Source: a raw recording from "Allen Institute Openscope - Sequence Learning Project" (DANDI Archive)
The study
Head-fixed mice on a running wheel passively watch 2 s natural movie clips (A, B, C) while two-photon microscopy images four visual cortical areas at two depths each, before, during and after training on the fixed sequence A-B-C. It asks whether cortical neurons come to predict a learned sequence, and whether this is common to several areas.

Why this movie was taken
One of many recordings, not chosen for its content; a random-order session with no earlier A-B-C training on record. Awake male mouse 684475, 101 days old, Cux2-CreERT2;Camk2a-tTA;Ai93(GCaMP6f); lateromedial visual cortex (LM), 275 µm deep, 54 min into the session. GCaMP6f in upper-layer excitatory neurons brightens when a cell fires. Left: fluorescence; right: same field as dF/F against each pixel's clip median, black 0% to white +52%. Flickering speckle is noise. 142 frames over 59.26 s (about 0.42 s apart), each averaging 4 raw frames; 1.19 µm per pixel; motion-corrected, smoothed. Stimuli (grey = blank screen): A from -1.2 s, then every 2 s from 0.8 s: B C A C B C grey grey A A A A A C C A grey A grey C A A A C B grey B A B C. Mean running speed 0 until 30 s, 1-5 cm/s to 42 s, then 6-11 cm/s.

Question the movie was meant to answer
Which cells in this LM field change in fluorescence, when, and is there any relation to the clips, grey screen or running?

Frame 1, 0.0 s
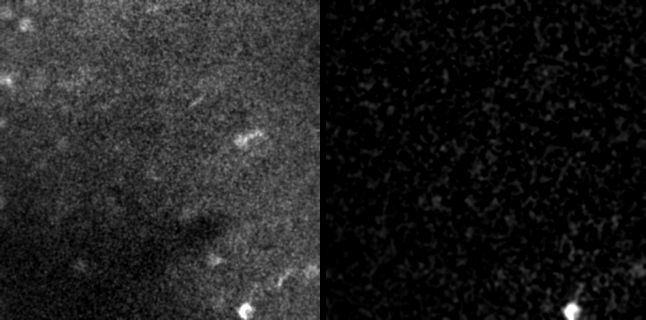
The tissue is LM, a higher visual area that receives much of its input from V1. The labelled cells are upper-layer excitatory neurons, whose spikes open voltage-gated calcium channels; calcium then binds GCaMP6f and raises its fluorescence. The signal rises within tens to hundreds of milliseconds and decays over several hundred, so at 0.42 s per frame it reports bursts, not single spikes. In mouse visual cortex generally, such neurons fire sparsely and selectively, and every visual area holds cells that running excites and cells that it suppresses (PMC8967903). Here, shuffled clips and grey gaps test whether cells follow a particular clip, a change of stimulus or the animal's state; with no prior A-B-C training on record, learned prediction is not expected.

Clip A has been on for 1.2 s and the mouse is still. One neuron at the lower edge of the field is already strongly active: its soma is bright and far above its own median, so its calcium rise began before the movie and cannot yet be tied to A. A right-edge soma is weakly raised too. The elongated structure right of centre, probably a dendrite or obliquely cut cell, and the cells near the left edge are bright but near their medians, so they reflect resting indicator, not a transient. The rest of the population is quiet. The dark lower-left region is probably shadowed by overlying vessels.

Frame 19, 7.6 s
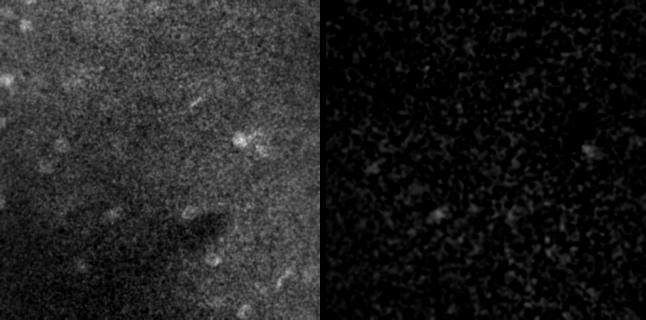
Activity in this LM network is brief and sparse, passing between different neurons while the mouse stays still. The lower-edge neuron returned near baseline by 0.8 s, as clip B began, so its burst had ended and calcium was being cleared. A top-edge cell fired 1.3 s into B (2.1 s) and was fading at 2.5 s.

The largest event is dendritic. At 2.9 s, as C replaces B, beaded parallel branches light up from the right margin; they peak at 3.4 s and are mostly lost by 4.2 s. No parent soma is seen, so its cell probably lies outside this plane, and either back-propagating spikes or local dendritic spikes could have admitted the calcium. The rise began within about 0.1 s of the clip change, so late B could have driven it.

Late in A (6.3 s), a neighbour of the lower-edge neuron fired more clearly, while the first rose only weakly. A late feature of A is possible, but two unequal responses cannot establish it.

At 7.6 s, 0.8 s into C, several scattered somata rise faintly together, including one beside the bright central-right structure and one at the edge of the vessel shadow. This could be weak shared drive from C, though a small focal shift could also reveal several cells at once. The bright structure now looks like a soma with close neighbours, so my dendrite suggestion was probably wrong. With no running, locomotion cannot explain these transients.

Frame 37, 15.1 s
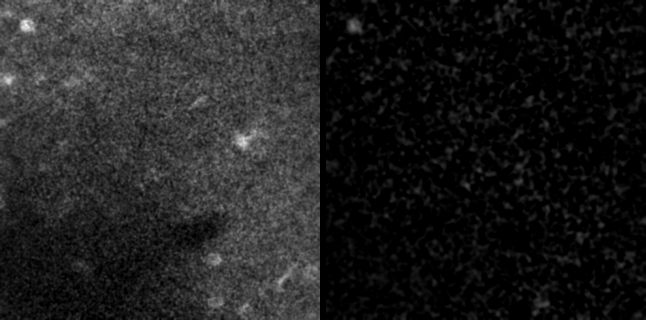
One neuron in the upper-left corner dominates this interval, firing two separate strong bursts while the rest of the LM field stays nearly quiet and the mouse sits still. Its soma is far above its median at 10.1 s, 1.3 s into B, at the noise by 10.9 s, and bright again at 12.2-12.6 s, late in C. It therefore does not respond to one clip alone; it may follow a feature shared by B and C, or fire on its own. By 13.9 s, 1.1 s into grey, only a faint residue remains. Lost visual drive could explain that, but its first burst also ended while a clip was playing.

At 15.1 s, over 2 s into grey, its neighbour rises moderately, too late for a simple offset response and probably from ongoing activity.

The faint rises of 7.6 s did not peak together: the cell at the shadow edge faded over about a second, while the soma beside the dark vessel grew until 8.4 s, late in C, and then decayed over another second. A cell beside the central-right soma rose separately at 9.2 s, early in B. Such staggered, gradual courses suit weak calcium transients better than one focal shift, so weak drive from C stays possible.

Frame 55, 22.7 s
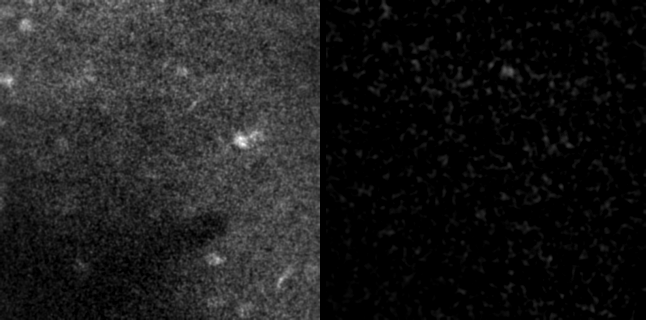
With the mouse still stationary, this LM population stays sparse even as clip A begins to repeat: single neurons fire in turn, with no group response. The upper-left neighbour active at 15.1 s dims within about a second while the screen is still grey, then rises again by 16.8 s, just as A starts, so that second rise probably began without a clip. At 17.7 s, 0.9 s into A, no soma stands out. At 18.9 s the same top-edge neuron that fired in B at 2.1 s transiently brightens. The second A has only just started, so its spikes probably came late in the first A, or were spontaneous; either way B is not required.

A small, flat structure at the upper right brightens for one frame at 20.2 s, 1.4 s into the second A, and is gone by 20.6 s. That is faster than the somata here clear calcium, so it may be a process or a brief focal excursion. A different cell to its left rises moderately at 22.7 s, late in the third A, having begun faintly at about 22 s. The central-right soma also flickers weakly at 21.0 and 22.3 s.

Different cells responding to identical clips suggests trial-to-trial variability or spontaneous firing rather than a reliable A response. The lower-edge pair stays near baseline at 20.2 and 22.7 s, late in A, which weakens my earlier late-A suggestion.

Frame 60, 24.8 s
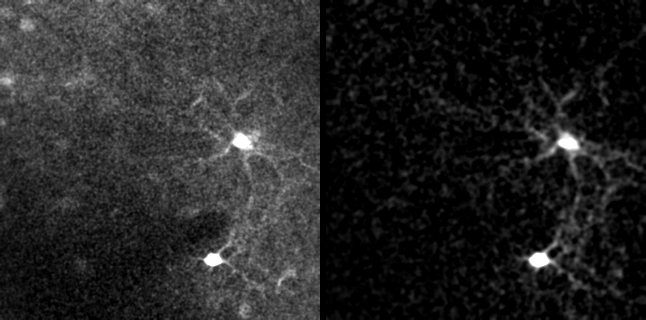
Two neurons in this LM field fire strong bursts almost together, the most intense activity so far, while the mouse remains still. The central-right cell and one below it are near baseline at 24.4 s but far above their medians at 24.8 s, and calcium also lights up their branching dendrites. Somatic spikes probably propagated back into the branches and opened voltage-gated calcium channels there; local dendritic spikes could have contributed. The branching confirms that the bright central-right structure includes a soma.

Their spikes probably came at the end of the fourth A, since the fifth is only just starting. The burst's near-simultaneity suggests shared input or a local connection, but the overlapping branches do not prove a synapse. Other cells barely change, so neither a focal shift nor a field-wide event explains it.

The neuron rising at 22.7 s peaked around 23.1 s and was nearly at baseline by 24.0 s. Its rise began before the fourth A, so that onset did not trigger it.

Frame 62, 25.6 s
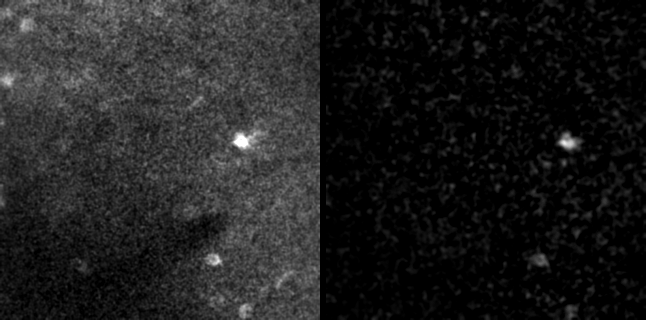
The two bursting neurons have stopped strong firing and are clearing calcium while the fifth A plays and the mouse stays still. Their dendrites lose about three-quarters of their signal by 25.2 s and reach the noise by 25.6 s, while both somata are still well above their medians at 25.2 s. Thin branches have a high surface-to-volume ratio, so pumps and exchangers probably clear their calcium faster; their weaker signal also reaches the noise sooner. As the lower cell dims, its soma becomes a ring, because GCaMP6f is largely kept out of the nucleus. By 25.6 s it is only slightly raised, whereas the central-right soma stays moderately bright, perhaps from a few later spikes or slower clearance.

A lower-edge neuron joins briefly, rising at 25.2 s and nearly gone at 25.6 s. It could be responding to the start of A or to input shared with the pair; one event cannot separate these. The pair's decline while A continues argues against sustained drive from the clip.

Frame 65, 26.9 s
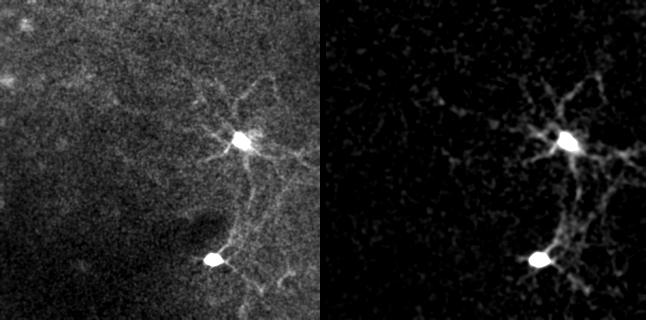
The same two LM neurons burst together again, about 2.1 s after their first joint burst, while the mouse is still stationary. Both had nearly cleared their calcium: by 26.1-26.5 s the lower soma is barely above noise and the central-right one only moderately raised. By 26.9 s both are far above their medians and the same branches have refilled with calcium, again consistent with spikes invading the dendrites. Which cell fired first is lost within one 0.42 s frame.

The repeat makes coincidence less likely and favours common input or coupling, direct or through other cells. The spacing is almost one clip length, and both bursts fall near the end of an A, the first followed by A and the second by C. A late-A feature could drive them, but a response to the clip change remains possible because C began only about 0.1 s ago. The pair showed no such burst around the first repeats of A, so any stimulus drive is unreliable, and two spontaneous bursts remain possible. The rest of the population stays quiet.

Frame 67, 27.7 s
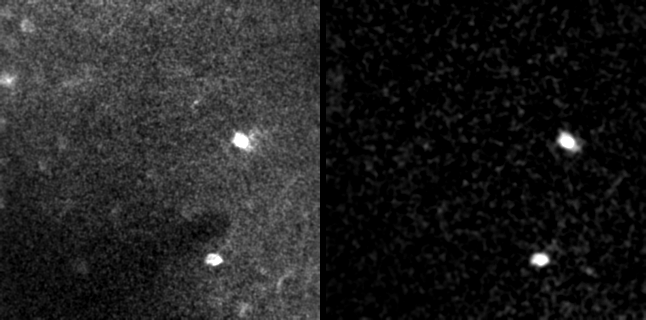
The pair's second joint burst is over, but calcium is leaving the two somata more slowly than after the first. Their dendrites lose most of their signal by 27.3 s and reach the noise by 27.7 s, repeating the earlier branch-before-soma order and suggesting that any later firing is too weak to light the branches again. At 27.7 s, about 0.8 s after the burst was seen, both somata remain far above their medians. At the same delay after the first burst, the lower cell was only slightly raised. It has dimmed in raw fluorescence and its centre looks darker again, but it changes little between 27.3 and 27.7 s.

The second burst probably contained more spikes, or a few followed it; calcium left from the first may also have added to the load. The display ceiling hides the peaks, so burst size cannot be compared directly. Clip C, now 0.9 s in, could support residual firing, but the pair shows no fresh rise to tie to it.

A left-edge neuron does rise modestly at 27.3 s, 0.5 s into C, with a small spot of proximal dendrite beside it, and is already fading at 27.7 s. It was silent through the three earlier Cs, so this may be a weak, unreliable response to C. The mouse is still.

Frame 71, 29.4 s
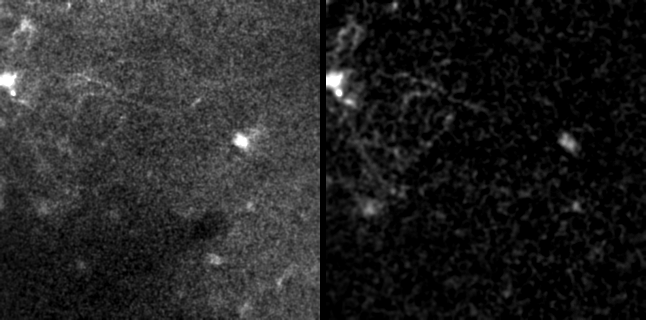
A left-edge neuron has probably fired a strong burst, with calcium spreading through neurites across the left of this LM field. The cell is near its median at 29.0 s but far above it at 29.4 s, when fine branches fan out beside it. Back-propagating spikes could fill its dendrites, though not every branch can be traced to this soma. Upper-left processes and a lower-left soma rise moderately too, suggesting shared drive; a small focal shift could add to the faint signals.

The second C is 0.6 s in, so its onset could be the trigger. The first of these two Cs evoked only a weak rise in this cell, at 27.3 s, but at nearly the same point of the clip. Recorded running begins only in the 3 s bin from 30 s, leaving a pre-movement rise in arousal possible but unmeasured.

The earlier pair keeps clearing calcium: the lower soma nears noise by 29.0 s, while the central-right one declines more slowly. Neither bursts again at the C restart, which argues against a fixed 2 s rhythm or a response to every clip restart; a late-A feature or chance remains possible.

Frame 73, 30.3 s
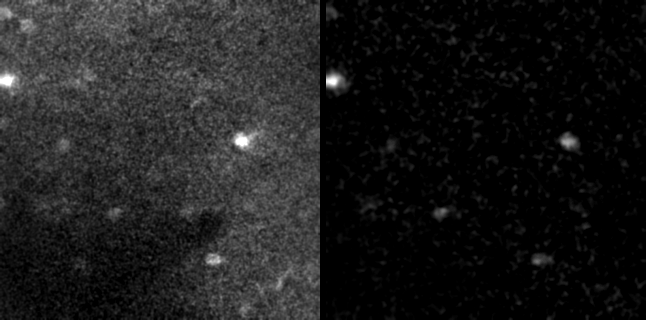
The left-edge neuron is clearing calcium after its burst while the second C continues, with the same branch-before-soma order seen in the central-right pair. Its fine branches lose more than half their signal by 29.8 s and reach the noise by 30.3 s; two spots beside the soma, probably proximal dendrite, are still bright at 29.8 s and gone by 30.3 s. The soma has shrunk but is still far above its median, so its load was large or some firing continued.

Two lower somata rise moderately at 30.3 s, another on the left rises faintly, and the upper-left corner soma rises weakly, 1.5 s into C. The lower soma at the vessel-shadow edge also rose during C at 7.6 s, and the corner soma fired late in C at 12.6 s, so weak drive from C is possible. Recorded running falls in the 3 s bin that starts at about this time, so arousal-linked gain could recruit them too. However, the rounded somata at the upper left replace processes in resting fluorescence, so a small focal shift may contribute. The central-right cell, no longer declining since 29.4 s, could reflect either that shift or a few new spikes.

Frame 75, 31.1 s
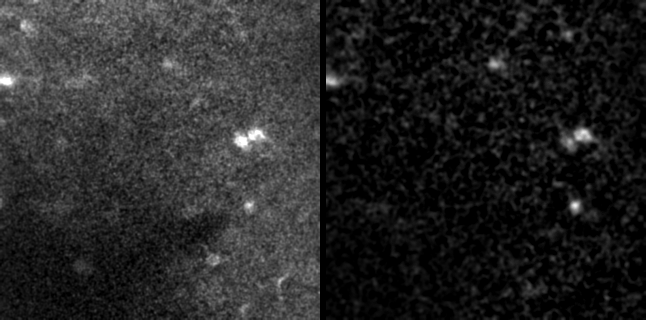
Several neurons on the right of this LM field become active together in the period when the mouse starts to run. By 31.1 s a soma right beside the central-right cell, a compact one below it and another near the top are clearly above their medians, although all were near baseline at 30.7 s. A is only 0.3 s in, so an onset response or running-related gain is possible, but earlier A starts evoked no such group. The soma beside the central-right cell is not the one that rose there at 7.6 and 9.2 s; it lies on the other side.

The fluorescence between cells also rises by about 2-3%, which may reflect neuropil activity, so the network as a whole could be briefly more active. Tissue movement at running onset remains an alternative, since a shift of focus can bring several somata into the plane at once; the shape of the rises over the next frames should separate the two.

Meanwhile the soma at the vessel-shadow edge, raised at 30.3 s, had already faded by 30.7 s. The left-edge neuron keeps clearing calcium. The central-right cell dims by 30.7 s, so the new spikes I suggested at 30.3 s now look less likely.

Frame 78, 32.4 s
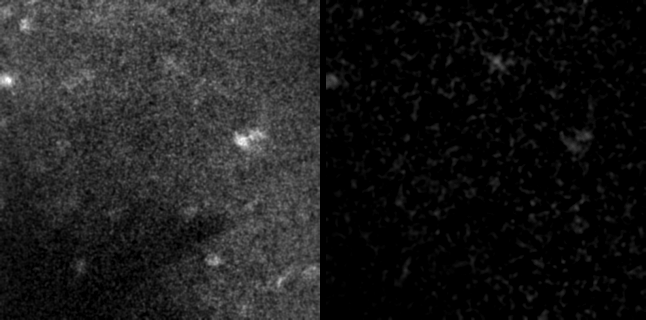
The neuron touching the central-right cell has probably fired a brief burst during clip A, about 0.7 s in. It climbs to far above its median at 31.5 s, while its partner stays only modestly raised. By 31.9 s it is dimming, and by 32.4 s it is near noise, with A still on. The top cell follows the same course, peaking at 31.5 s and fading over about a second to a faint, branched trace. A rise over two frames and a gradual decay fit calcium entry and clearance, so spikes explain these two cells better than a change of focus.

The compact cell's loss within one frame is faster than the earlier somatic clearances, so it may have slipped out of focus or had only a small load. The left-edge neuron continues its slow decline from the 29.4 s burst and is still slightly raised.

At 32.4 s the field dims slightly and the central-right pair blurs, so movement may exaggerate the last drop. Early running thus brings no sustained, population-wide rise, and one response cannot separate A from arousal.

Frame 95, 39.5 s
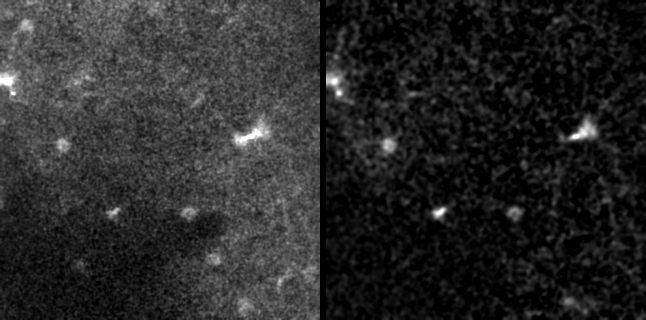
This LM network returns to brief firing in single cells, then several neurons are active together 0.7 s into C, while the mouse runs slowly. The central-right cell's neighbour brightens again at 35.3 s, 0.5 s into A, close to where it fired in the previous A, so an early-A response is possible. A compact soma at the edge of the vessel shadow bursts by 33.6 s, 0.8 s into grey, and clears by about 36 s, during A. The lower soma of the earlier pair rises moderately at 32.8 and 37.0 s, each time as a clip A gives way to grey. At 37.4 s, 0.6 s into the next grey, a soma beside the dark vessel fires strongly, with a weaker rise at the lower edge; the vessel-side soma stays high until 38.2 s and then clears calcium steadily, while the compact cell re-rises faintly. Spikes during blank screens point to internal drive, running-linked gain or responses to clip removal; the earlier greys were quiet in these cells.

At 39.5 s the left-edge neuron is bright again with its two proximal spots, at nearly the same point in C as at 27.3 and 29.4 s. That strengthens a C response, though it is unreliable because the first three Cs failed. The central-right neighbour, a left soma and the compact cell rise too, and the fluorescence between cells lifts by 3-4%, suggesting shared drive. The central-right cell's outline had already thinned at 39.1 s, so some movement is also likely.

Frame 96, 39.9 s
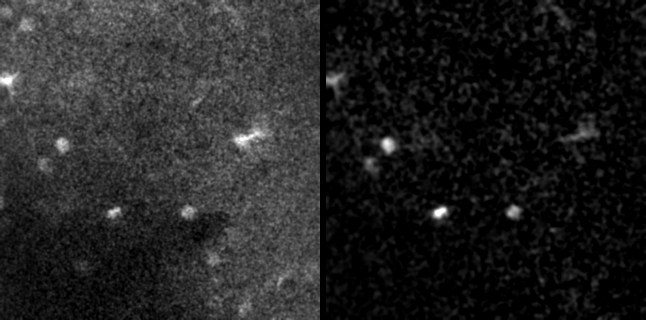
Activity during this C is passing from the left-edge neuron to other cells, 1.1 s into the clip. The left-edge soma falls from far above its median to modestly raised, and its two proximal spots disappear, leaving short Y-shaped processes at the soma. Its branches also dimmed before the soma after the 29.4 s burst, so calcium clearance after a smaller burst could explain much of this, although a slight focal change may have altered the outline.

Meanwhile the left soma and compact cell brighten further, another soma appears below the left one, and the vessel-side soma stops declining and begins to rise again. The central-right neighbour, by contrast, loses more than half its signal. Cells moving in opposite directions within one frame fit separate bursts better than a single change of plane, which is also less likely because the thin process joining the central-right pair looks much the same as it did at 39.1 and 39.5 s.

Successive features of C could recruit these cells in turn, but one such sequence cannot be told from chance. Slow running continues, so arousal may add gain.

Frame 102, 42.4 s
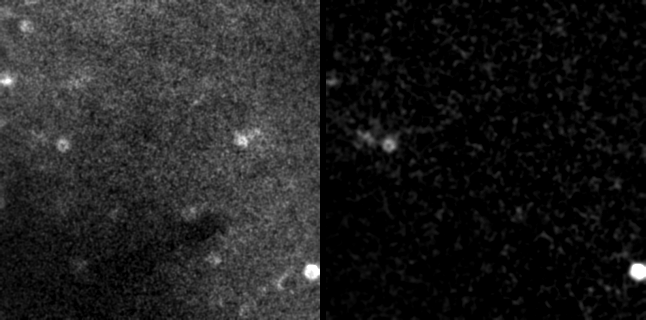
The vessel-side neuron fires a second burst 1.5 s into C, then clears calcium steadily. Its soma jumps from moderate at 39.9 s to far above its median at 40.3 s, stays strong at 40.8 s and is nearly at noise by 42.0 s. It rose weakly at almost the same point in C at 8.4 s, but its strong burst 0.6 s into grey (37.4 s) shows that C is not required, and its silence 1.6 s into A argues against a fixed 2 s rhythm.

The left soma, the one below it and the compact cell all drop steeply between 40.3 and 40.8 s, as C ends. Loss of C-linked drive and clearance could explain this, and a slight focal shift may steepen it.

A right-edge neuron then rises at 42.0 s and peaks strongly at 42.4 s, late in A. The same soma was weakly raised at about this point of A at 0.0-0.4 and 20.2 s, while the mouse was still, so a late-A preference is possible; most other As left it silent. Running quickens at about this time, so arousal could have enlarged the response. The left soma also returns, as a ring, and the central-right soma rounds up again, so some refocusing may contribute there.

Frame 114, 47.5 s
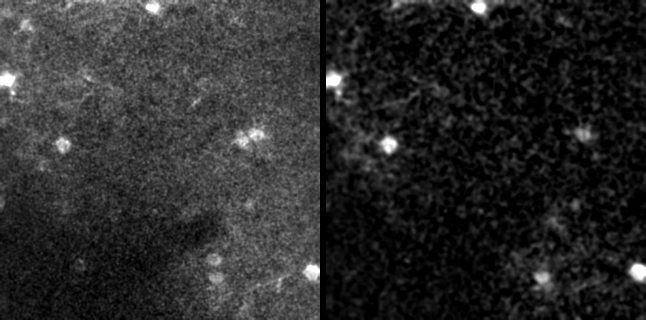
The right-edge neuron bursts late in each of three successive As, and then several LM neurons are active together 0.7 s into C. After its 42.4 s peak, the right-edge cell clears over about 1.3 s, fires again at 44.1 s, clears, and fires again at 46.2 s: 1.3-1.6 s into each A. The gradual decays, and a neighbouring curved process that keeps its shape, favour real bursts over refocusing. It missed the two As at 30.8 and 34.8 s, so faster running may gate or amplify a late-A response. The left soma joined it late in the first two As (42.4 and 44.6 s) but not the third. A small cell below the central-right pair fires at 45.8-46.2 s, during the third A, and then clears.

At 47.5 s the left-edge neuron rises far above its median with its spots and fine neurites, as it did at nearly the same point in C at 29.4 and 39.5 s. It missed the first three Cs, responded weakly at 27.3 s and strongly to the last three. The first two responses came with the mouse still, so running is not required; chance remains possible.

The left soma and central-right neighbour rise as at 39.5 s, now joined by top-edge and lower somata, while fluorescence between cells lifts by 3-5%. The right-edge cell fires here too, so A is not required for it. Shared drive from C is likely, but running could contribute.

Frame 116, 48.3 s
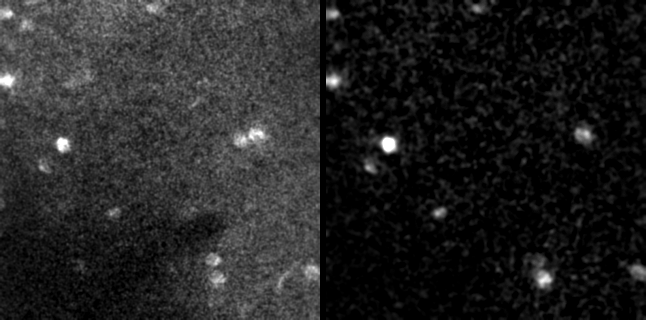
The response during C now moves to a second set of LM neurons, with a similar order to the 38.8 s C. The left-edge cell clears calcium: its fine branches are largely lost by 47.9 s, while its soma is still well raised at 48.3 s. The left soma, already bright at 47.5 s, stays far above its median from 1.1 s into C, as the soma below it strengthens, and the compact cell at the vessel shadow joins by 48.3 s. The same three were bright at 39.9 s, also 1.1 s into C. Weaker rises of the compact cell and the soma below the left one accompanied C at 7.6 s, before any running. Successive features of C could recruit them in turn.

The upper-left corner soma also rises at 48.3 s, 1.5 s into C, close to where it fired in C at 12.2-12.6 s.

One of the lower two somata peaks at 47.9 s and partly clears by 48.3 s while its neighbour stays low, which favours real spikes. The right-edge soma drops by more than half within one frame, and a thin process near it fades, so its burst has ended or movement has removed it from the plane. Running during both of the larger C responses leaves arousal, or a recurring focal shift, possible.

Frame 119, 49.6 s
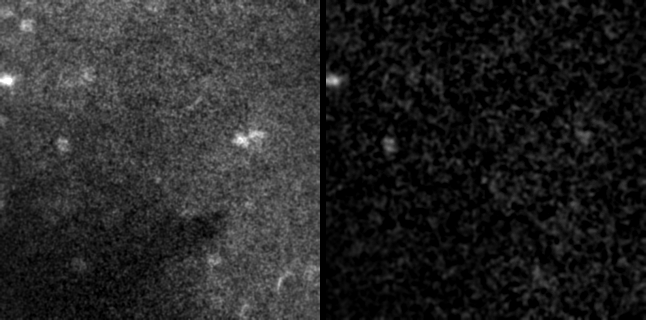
The C-linked activity ends as clip B replaces C at 48.8 s, and B's first 0.8 s recruits no clear new group of somata in this LM field. The brighter of the lower two somata dims in steps and reaches the noise by 49.6 s, as expected when calcium is pumped out after a burst. The left soma falls to a moderate ring at 48.8 s and almost to noise at 49.2 s, about halving or more with each frame. It also fell steeply as the 38.8 s C ended, so loss of C-related drive followed by clearance is a reasonable reading.

Movement may exaggerate the fall. The central-right pair merges at 48.8 s as its neighbour's signal vanishes, then separates again by 49.2 s, while the left-edge soma dips and recovers without its neurites relighting. By 49.6 s the fluorescence between cells has lifted by 2-3%, perhaps a diffuse neuropil response to B. The left soma's slight return at 49.6 s is larger than this lift, so it could be refocusing or a few spikes. The mouse is still running, so running alone does not sustain the group response.

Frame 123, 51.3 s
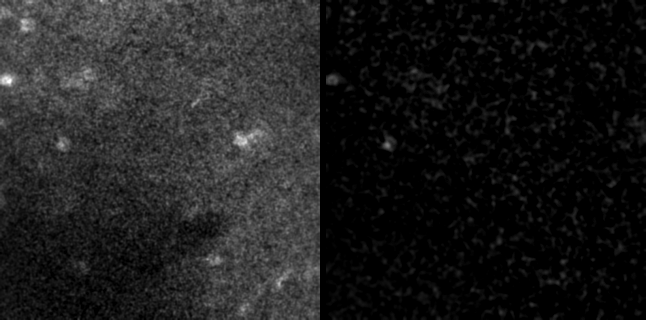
The left neuron of this LM field fires a strong burst late in B while the mouse runs. Its soma builds from weak at 49.6 s to moderate at 50.0 s and far above its median at 50.4 s, 1.6 s into B, so the slight return at 49.6 s was more likely early firing than refocusing. The left-edge cell dims steadily meanwhile, which argues against a focal change lifting everything nearby. Because this neuron also rose during C and late in two As, no single clip is required; it may follow a feature shared by them, or running may add gain. I noted no burst from it in the two earlier Bs, when the mouse was still.

The upper-left corner soma rises moderately at 50.0 s, 1.2 s into B, close to where it burst in B at 10.1 s. The brighter of the lower two somata rises again from 50.0 s and fades by 51.3 s, while a soma at the right edge brightens briefly.

The left neuron is already dimming at 50.9 s, just after grey began, so its burst probably ended at or before B's offset. Its further fall to a weak ring at 51.3 s fits calcium clearance. The whole field, about 3% brighter during B, returns to its usual level at the same time, as if a diffuse neuropil response had ended with the clip.

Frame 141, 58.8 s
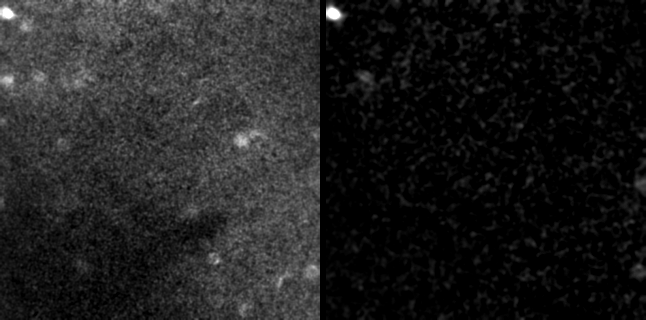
This LM network ends as it began, with brief bursts passing between different neurons, although the mouse now runs faster. At 52.1 s, 1.3 s into grey, a diffuse cloud and branching neurites light up beside the central-right pair, peaking at 52.5 s; the branches are soon lost and by 53.8 s only a faint cloud remains. The missing compact soma suggests a neuron just out of focus whose dendrites cross this plane, firing without a clip.

A soma left of centre begins to rise late in B, at 54.2-54.6 s, peaks at 55.1 s, 0.3 s into A, and is gone by 56.3 s, so A did not trigger it. The right-edge cell fires late in B at 54.6 s, dims, then peaks again at 56.3 s, 1.5 s into A, and once more late in the next B at 58.4 s. It has now burst late in four As since 42 s, which supports a late-A preference, but its late-B and C bursts show that A is not required.

The upper-left corner neuron fires strongly from 58.0 s, 1.1 s into B, and is still bright at 58.8 s. It burst at 1.3 s into B at 10.1 s and rose moderately at 1.2 s into B at 50.0 s, but missed two other Bs, favouring an unreliable B response. The left neuron stays quiet, weakening its link to late B. C begins at 58.9 s, so its response cannot yet be retested.

